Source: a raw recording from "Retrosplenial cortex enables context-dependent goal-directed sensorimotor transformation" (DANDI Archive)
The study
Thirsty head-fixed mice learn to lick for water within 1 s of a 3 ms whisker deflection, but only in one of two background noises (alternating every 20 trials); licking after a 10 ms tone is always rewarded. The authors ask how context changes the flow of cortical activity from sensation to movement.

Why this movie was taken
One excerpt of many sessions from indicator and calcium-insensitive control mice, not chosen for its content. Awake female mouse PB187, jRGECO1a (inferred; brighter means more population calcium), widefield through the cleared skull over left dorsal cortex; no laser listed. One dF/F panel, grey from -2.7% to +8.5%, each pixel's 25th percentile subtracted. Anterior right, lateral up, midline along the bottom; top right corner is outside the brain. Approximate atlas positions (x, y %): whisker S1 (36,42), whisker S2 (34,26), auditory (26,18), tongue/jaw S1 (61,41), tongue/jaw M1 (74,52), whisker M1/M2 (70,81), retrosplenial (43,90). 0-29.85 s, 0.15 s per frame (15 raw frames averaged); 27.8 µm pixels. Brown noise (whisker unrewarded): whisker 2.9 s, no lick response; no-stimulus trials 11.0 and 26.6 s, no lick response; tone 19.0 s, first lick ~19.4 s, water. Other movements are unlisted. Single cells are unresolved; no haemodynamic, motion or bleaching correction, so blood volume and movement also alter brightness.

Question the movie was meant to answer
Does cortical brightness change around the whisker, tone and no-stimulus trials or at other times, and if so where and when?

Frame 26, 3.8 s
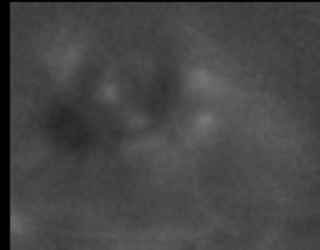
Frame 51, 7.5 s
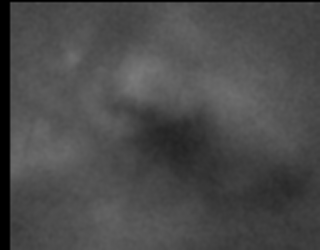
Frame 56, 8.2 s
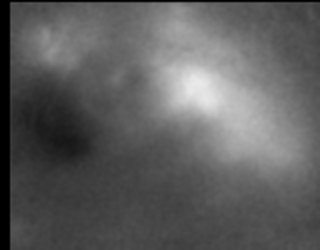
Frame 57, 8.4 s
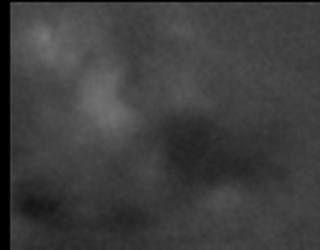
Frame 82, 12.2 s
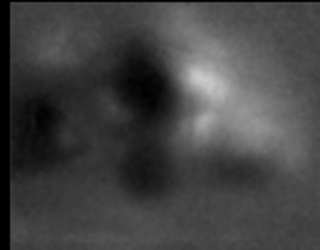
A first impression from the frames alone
One sharply bounded S1/S2 domain flips between bright and dark states. Seen: roughly the same round territory is strongly raised at 0.8, 14.6, 16.2 and 18.8 s, and strongly lowered at 1.7, 4.2, 10.2, 12.2, 13.5, 15.5, 15.8 and 22.9 s. The dark discs are nearly as compact and sharp-edged as the bright ones, while neighbours can be active. Inference: a local module may switch between an up state and an actively silenced state, since passive decay would not be expected to give a sharp disc below the usual baseline. Shared thalamic drive or feedforward inhibition are candidates.

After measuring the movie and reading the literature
A whisker-area patch brightens and dims with motor cortex
A roughly round patch in the front part of the whisker or face touch area of an awake mouse's brain brightens and dims within a fraction of a second, together with a small spot in motor cortex, but it varies continuously rather than flipping between two states, and whether its dark moments are active shut-downs is untested.

First, what cannot be tested here: whisker and face video, laminar recordings, reflectance and raw-rate brightness were not available, so the cause of the dark discs stays open.

A patch of anterior somatosensory cortex in this awake mouse does become conspicuously bright (4 of 4 named frames) and dark (8 of 8), with the darkest touching the display floor. It lies near x 45%, y 32%, in front of both listed whisker S1 and S2 sites, so anterior whisker or neighbouring face S1 is likelier than the S1/S2 border (inference). The blobs shift and change shape; mean bright and dark masks overlap with IoU 0.57.

The 'two states' reading is not supported. The patch's brightness has no detectable second mode, by a test that found synthetic two-mode data, in 0 of 5 indicator movies. Nor must dark mean silenced: zero is each pixel's 25th percentile, and 24.5% of frames fall below it. Thy1-jRGECO1a half-decay is 110-180 ms, so even the fastest falls are compatible with decay from tonic activity, given an unmeasured floor (inference).

What is seen is a sensorimotor module. A compact motor-cortex spot follows the patch at zero lag (local r=0.81), low in 27 of 27 dark frames and high in 25 of 27 bright ones. Frames chosen by the motor spot alone reproduce the patch in both directions. Coupling recurs in 4 of 4 other indicator movies, weakly in PB173 (22 of 33 dark frames) and by partial correlation in the laser movie. In one tdTomato mouse the motor spot is also low in 19 of 21 dark frames, so sign alone is not specific, but fast local changes are about thirteen-fold smaller.

One measurement favours the first reader's inhibition idea: the neighbouring jaw site is raised in 20 of 27 dark frames. Its raw correlation with the patch is nonetheless positive (0.30), and separate movements could explain it. I give active silencing about 18%. My own patch-chosen footprint match (0.90, 0.93) is partly circular, since tdTomato nearly passes it, and I no longer lean on it.

The source paper reports spontaneous seed correlations with whisker motor cortex as an intermediary node, and barrel-motor coupling in spontaneous calcium activity is published (PMC5328594). Dark discs also occur elsewhere: jaw S1 in this movie, posterior cortex in PB190. A 2.67 Hz rhythm shared by patch and motor spot appeared in 1 of 4 movies at this rate (p=0.019, post hoc). Raw-rate data with whisker video would test it.

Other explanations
Active silencing by feedforward or surround inhibition, perhaps competition with the jaw area (about 18%; also possible as a partial cause). For: jaw site raised in 20 of 27 dark frames, fast falls. Against: no second mode; motor spot falls too, 27 of 27; raw jaw-patch correlation is positive, r=0.30. The jaw contrast could also reflect independent movement. Bulk calcium cannot separate inhibition from lost excitation.

Local up/down states (about 5%). For: dark spells up to five frames, 0.75 s. Against: no bimodality; but 0.15 s averaging could hide brief states. The same mouse's laser movie at 0.05 s is also unimodal in local contrast (p=0.595), though its raw signal favours two Gaussians (BIC +24.1; four joined trials with laser).

Blood volume, movement or registration (about 2% as main cause). Against: frame-to-frame local change SD 0.106% in tdTomato vs 1.41%; shift 0.1 px. For a minor part: vessels visible, tdTomato motor spot also low in 19 of 21 dark frames. One control mouse only.

Averaging, projection and excerpting: percentile subtraction sets the sign of 'dark', clipping flattens its floor, averaging 15 raw frames can alias or blur fast events, and 30 s is a small sample. None would make a local patch absent at this size in tdTomato.

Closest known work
NEAREST: PMC5328594 (passages opened; Xiao et al., eLife 2017). Single barrel-cortex spikes link to GCaMP activity in barrel and motor cortex, explained by intracortical projections and citing Ferezou 2007 and Mohajerani 2013; thalamic spikes report cycles of cortical inhibition/excitation. Same: S1-M1 module in spontaneous activity. Differs: spike-triggered averages, GCaMP. Left as new: only that the module's low phase can be seen as compact dark discs in single 0.15 s frames, a detail of display more than biology.

PMC13313688 (source, opened): seed correlations of spontaneous activity. Differs: averaged over windows, listed seed sites.

PMC7026117 (opened): spontaneous barrel-region depolarisation motifs. Differs: voltage dye, depolarisations only in the passages read.

PMC7179949 (opened): LocaNMF decomposes widefield calcium into area-localised components. Same: fixed footprint, varying amplitude. Differs: not about dark discs.

PMC5444901 (opened): interneurons gate up/down transitions spreading over millimetres. Differs: large-scale, electrophysiology.

PMC6181368 (opened): decay kinetics only.

PMC10860602 and PMC5196025 (abstracts only): whisking-related inputs to wS1; wM1 defined by its wS1 input.

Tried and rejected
Bimodality by Silverman's test and Gaussian-mixture BIC, with positive and negative controls: rejected. Against this: raw ROI in PB173 and the laser movie gave BIC gains of 6.3 and 24.1, Silverman 0.075 and 0.195; their local contrast gave -16.1 and -13.4.

Footprint test chosen by the patch itself: downgraded, because tdTomato passes it nearly as well (0.79, 0.88). The motor-chosen version separates them (tdTomato 0.46, -0.01) in the main movie, but is weaker in PB173 (mid-bright 0.65, bright-dark 0.52) and the laser movie (mid-bright 0.65).

Uniqueness of the patch: high local variability (99th percentile in main, 84-92nd in other indicator movies), but the jaw S1 site has as many dark excursions (26 vs 27 frames below -1%) and PB190 shows a large dark disc in posterior cortex.

Dark rebound after bright peaks: none clear (minimum -0.54 vs mean 0.22; 8 peaks).

First registration call failed on a software argument, redone in a check. Ten literature searches returned no local bright/dark disc switch.

